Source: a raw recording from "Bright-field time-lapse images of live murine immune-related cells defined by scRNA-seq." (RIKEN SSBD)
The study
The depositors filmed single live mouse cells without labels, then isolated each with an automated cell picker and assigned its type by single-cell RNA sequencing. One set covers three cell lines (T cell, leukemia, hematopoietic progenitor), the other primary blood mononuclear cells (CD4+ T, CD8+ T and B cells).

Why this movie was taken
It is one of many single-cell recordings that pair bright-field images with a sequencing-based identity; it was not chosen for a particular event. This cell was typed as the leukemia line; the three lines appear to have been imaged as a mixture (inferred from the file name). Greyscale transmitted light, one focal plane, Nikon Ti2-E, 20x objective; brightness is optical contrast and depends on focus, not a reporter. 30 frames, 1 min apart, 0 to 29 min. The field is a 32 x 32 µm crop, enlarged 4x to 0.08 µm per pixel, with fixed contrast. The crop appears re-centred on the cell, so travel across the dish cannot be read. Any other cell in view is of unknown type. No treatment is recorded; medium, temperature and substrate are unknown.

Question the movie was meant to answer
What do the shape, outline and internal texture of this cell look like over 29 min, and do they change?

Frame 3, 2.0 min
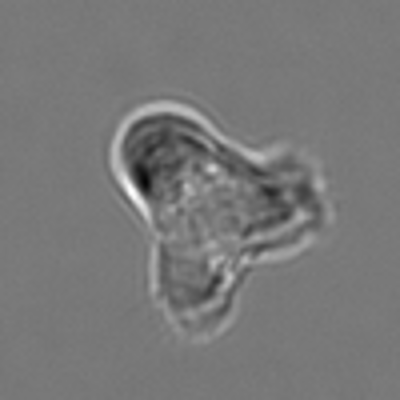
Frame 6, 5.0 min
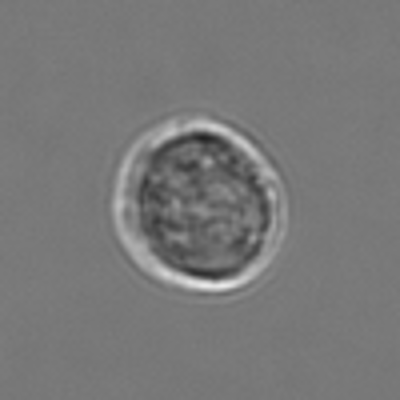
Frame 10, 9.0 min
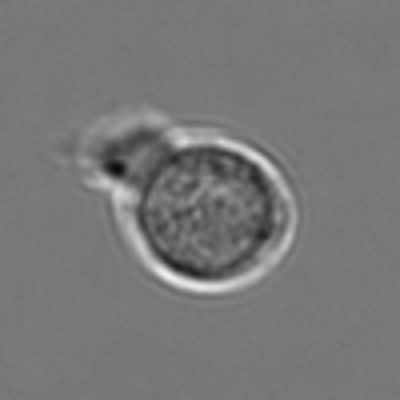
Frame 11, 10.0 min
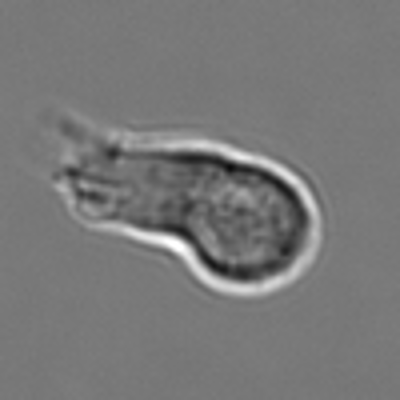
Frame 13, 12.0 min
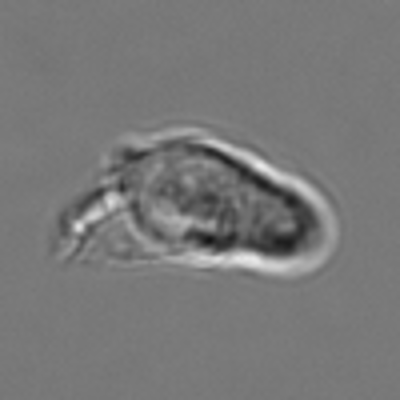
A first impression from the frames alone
The near-round cell may carry a site that foretells its next protrusion, near the former blunt pole. At 4 min a smooth, organelle-poor crescent lies on one side. The pale margin stays somewhat wider there at 5 min, a cleft and spike open on that side at 7 min, doubled contours follow at 8 min, the protrusion appears at 9 min and the club extends that way at 10 min. The notes link only 7-10 min. From 0-3 min the blunt pole occupied roughly this side, so the axis re-formed close to reversed. That could mean polarity was inverted during rounding, with a weak local cortical or membrane asymmetry as the seed. An elongated cell tipping through vertical could also exchange its ends.

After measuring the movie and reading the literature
Rounded leukemia cell: no clear early protrusion mark
In one filmed leukemia cell that rounded up for about four minutes, the next protrusion came out near where its blunt end had been, but its edge gave no dependable one-sided warning until a small spike appeared two minutes beforehand.

Two limits first. The claim rests on one rounding event in one cell, and the tests that could show polarity inversion (z-stacks, actin and myosin reporters, many events) cannot be run here.

A leukemia cell with a blunt end and ragged protrusions draws them in, is near-round for about four minutes, then protrudes again. The first reader proposed that its left margin, near the old blunt pole, marks the site early and that polarity may have inverted.

The sequence is real. The cell is near-round in frames 6-9 (aspect 1.02-1.14). A spike and cleft open at 155-165 degrees in frame 8, a bud follows at 145-155 in frame 10, and the club tip is at 151 in frame 11. The old blunt pole was near 135 degrees by eye. So the protrusive end appeared near the old blunt pole, 1 of 1; a random site would do so about 1 time in 9.

The early mark is not dependable. Measured from a fitted body circle, the right margin is wider in frames 5-6 and the left in frames 7-9, by about one native pixel or less after frame 5. That late left lean favours the reader, but the spike is already out in frame 8. Local rim width favours the left in frames 5, 6 and barely 8, and the right in 7 and 9. The two measures agree in one frame of five. Both detect the bud, so neither is blind.

Across 21 outgrowths in six movies, rim width a minute earlier did not predict the site (mean percentile 0.50), but outline radius did (0.73). This goes partly against my reading: a small bulge often precedes an outgrowth. It may be an outgrowth already begun, or centring error. In our cell the outline in frame 9 was equal on the two sides. The one comparable rounding, in plate1_77, budded at both its former blunt side and elsewhere.

Rolling remains open. Later in this movie the blunt end lies over the body end-on and emerges elsewhere. Width and volume do not settle whether frames 6-9 were truly spherical, because other frames overlap them.

The raw data could produce part of the effect: one focal plane projects a tilted body as doubled contours, halos widen with defocus, four-fold enlargement hides a 0.32 µm pixel, and one frame a minute misses the onset. Re-centring hides travel. None of these makes the spike or bud.

The record is silent and its paper was not found. The nearest paper opened, PMC10150694, already finds that early asymmetry does not predict the winning front in HL60 cells. What is left is one label-free example.

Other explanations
1. Tumbling exchanges the ends (about 35% as a contributor, not exclusive). For: in this movie the blunt end is at the right (frames 14-19), lies over the body in end-on view (21-22), then emerges at the top and upper left (23-24); frame 5 has overlapping contours that fit a tilted body. Against: frames 6-9 are 11.9-12.4 µm wide, more than the club in frames 11-13, 16 and 17 (8.7-9.8). But the bent frames 14-15 are 11.5-11.8 and lobed frames 3-5 are 11.0-14.6, so width does not decide it. The rotational volume in frames 6-9 (901-1005 µm3) lies within the 638-1239 of the other frames, too scattered to decide (all).
2. Polarity inversion seeded by a local cortical asymmetry (about 8%). For: bud near the old blunt pole, smoother left crescent, small left lean in frames 7-9. Against: wider right margin in frames 5-6, measures that disagree, no reporter.
3. Halo or defocus asymmetry (may account for the one-pixel differences). For: the mostly round plate10_21 cell, with only small blebs, has a lopsided rim (mean 47 deg, concentration 0.82). Against: the mean direction differs between movies (244, 18, 189, 310 deg), so no single illumination tilt is shown; it cannot make the crescents or spike.
4. Persistence of a bulge already begun: fits outline percentile 0.73; ordinary continuity, not separately tested.
5. Repeated frames: excluded (minimum consecutive difference 4.72).

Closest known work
Nearest: PMC10150694 (opened, passages): in HL60 cells no early structural asymmetry predicts the winning front. Same: asks whether asymmetry foretells direction; largely negative. Differs: competing fronts at an obstacle, hundreds of cells, reporters.
PMC4328143 (opened, passages): zebrafish progenitors polarise stochastically, also in suspension, from cortical contractility fluctuations. Same: round cell breaks symmetry without an external cue. Differs: stable-bleb fish cells, no return to a former pole.
PMC8595366 (opened, passages): HL60 reversal by optogenetic stimulation of the rear; weakly polarised cells reverse. Same: old rear becomes front. Differs: forced, in channels.
PMC5532237 (opened, passages): contour geometry predicts bleb sites in rounded Dictyostelium under agarose. Same: outline as predictor, as in my outline result. Differs: concave curvature, resistive gel.
PMC7010256 (opened, passages): CLL cells polarise spontaneously; some spherical cells keep polarised CD50/CXCR4. Same: leukemia cells, hidden polarity. Differs: human, no protrusion site.
PMC9337749 (opened): bleb review; only its reference list was returned.
Left as new: one label-free example in a mouse leukemia line; no new principle.

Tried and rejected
A check gave no output (cause unknown); redone as a check. A check crashed on an empty threshold; redone as a check. Automatic pole finding failed for lobed frames 1-4. Local rim width is split by the doubled contours of frames 8-9: at 145 deg its percentile was 0.22, 0.69, 0.04, 0.21 and 0.00 in frames 5-9, i.e. low rather than high. An argument that width and volume prove true rounding was withdrawn, because other non-round frames overlap both. The 21 outgrowths mix spikes, blebs, buds and possible debris (plate1_30 frame 29). No tool calls remained for running the circle-fit margin on them or for an off-centre correction.

